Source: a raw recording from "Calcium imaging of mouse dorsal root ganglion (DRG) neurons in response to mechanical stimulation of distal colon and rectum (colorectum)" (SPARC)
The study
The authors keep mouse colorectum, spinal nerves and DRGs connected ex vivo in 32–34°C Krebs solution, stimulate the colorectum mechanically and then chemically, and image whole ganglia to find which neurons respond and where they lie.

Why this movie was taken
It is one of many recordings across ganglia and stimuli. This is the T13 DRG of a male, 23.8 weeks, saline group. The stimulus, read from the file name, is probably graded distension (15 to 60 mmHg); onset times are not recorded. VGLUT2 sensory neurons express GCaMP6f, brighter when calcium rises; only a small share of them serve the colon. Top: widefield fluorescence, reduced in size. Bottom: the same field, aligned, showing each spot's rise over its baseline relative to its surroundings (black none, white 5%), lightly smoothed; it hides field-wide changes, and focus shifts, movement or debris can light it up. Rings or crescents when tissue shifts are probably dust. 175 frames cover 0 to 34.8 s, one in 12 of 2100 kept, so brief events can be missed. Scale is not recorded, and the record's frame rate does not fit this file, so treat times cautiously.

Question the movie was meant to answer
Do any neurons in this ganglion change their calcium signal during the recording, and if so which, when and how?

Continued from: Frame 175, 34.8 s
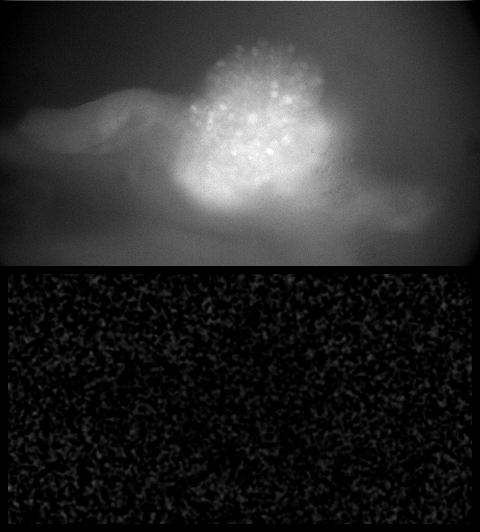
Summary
Each soma in this ganglion reports spikes that may begin in distant endings: spikes open voltage-gated calcium channels, GCaMP6f brightens, and pumps and buffers then restore rest. Most somata showed no detectable rise. The upper-half neuron burst near 1.8 and 3.2 s and gave a small response near 22.7 s. The flank neuron was raised at the start, again near 1.8 s and at 8.6 s. The upper-edge neuron rose at 6.8 s and stayed above the map's 5% ceiling from about 7.4 to 13.8 s; its widefield brightness shows volleys, with peaks near 8, 9.2, 10.0, 11.6 and 13 s and up to about 45% above rest, then decay to near rest by about 16 s. The deep neuron began at about 10.8 s, peaked near 12.4 and 14.0 s and faded to near rest by 16.6 s, then gave smaller bouts from 17.0, 19.6 and 22.6 s and a very small one at 33.4 s. The nerve-side neuron probably fired near 13.6, 23.8 and 26.0 s. Broad lower patches never showed a sharp onset; focus and position stayed steady, so they may be deeper neurons out of focus. All times depend on an uncertain frame rate: a related study recorded at 100 frames per second (PMC6513768), which would shorten every interval to about 0.6 of that given.

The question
Yes, but the movie answers only partly. Three neurons clearly changed calcium: the upper-half cell (about 1.6 to 4 s), the upper-edge cell in one long run of volleys (6.8 to about 16 s) and the deep cell in four bouts (10.8 to about 24.8 s) plus a probable faint fifth at 33.4 s. At 12.0 s the upper-edge and deep cells are both raised; at 17.4 s the deep cell alone; at 34.8 s none. The flank cell (to about 2 s, and 8.2 to 10 s) is very likely, and the nerve-side cell is probable. Compact signals that return to the same somata, with the tissue still and sharp, favour firing over movement. The movie cannot show whether distension caused it, give spike counts, or exclude missed brief or deep events.

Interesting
1. The upper-edge neuron gave one run of volleys, while the deep neuron gave a long bout and then shorter, smaller ones. In the mucosal shear recording at the same focal level, the deep and nerve-side cells were active and the upper-edge and upper-half cells were silent. The silent pair could be stretch-selective afferents; the deep cell could respond to several stimuli or fire spontaneously. One shear trial is weak evidence. Splanchnic stretch afferents, which reach thoracolumbar ganglia such as this one, adapt faster than pelvic ones (PMC6288476), so adaptation could also end a response. Repeated pressure steps with synchronised pressure recording, a stimulus-free recording, then blocking conduction in the nerve, would separate these.

2. Some responses overlapped: upper-half with flank near 1.8 s, deep with upper-edge from 10.8 s, and deep with upper-half near 22.7 s. This could reflect shared gut drive or communication between somata through satellite glia, gap junctions and purinergic signalling, as described in sensory ganglia (PMC4602093). Confidence is low, because each cell also fired alone. Repeated trials, with stimulation of one soma and blockers of these pathways, would test it.

3. Resting brightness did not predict firing: many bright somata stayed silent, while the upper-edge cell, barely visible at rest, gave the largest response. Brightness may reflect GCaMP expression or depth. I am fairly confident of the mismatch. Retrograde tracing from the colon and a calcium-independent reference label would show whether the silent cells serve other tissues.

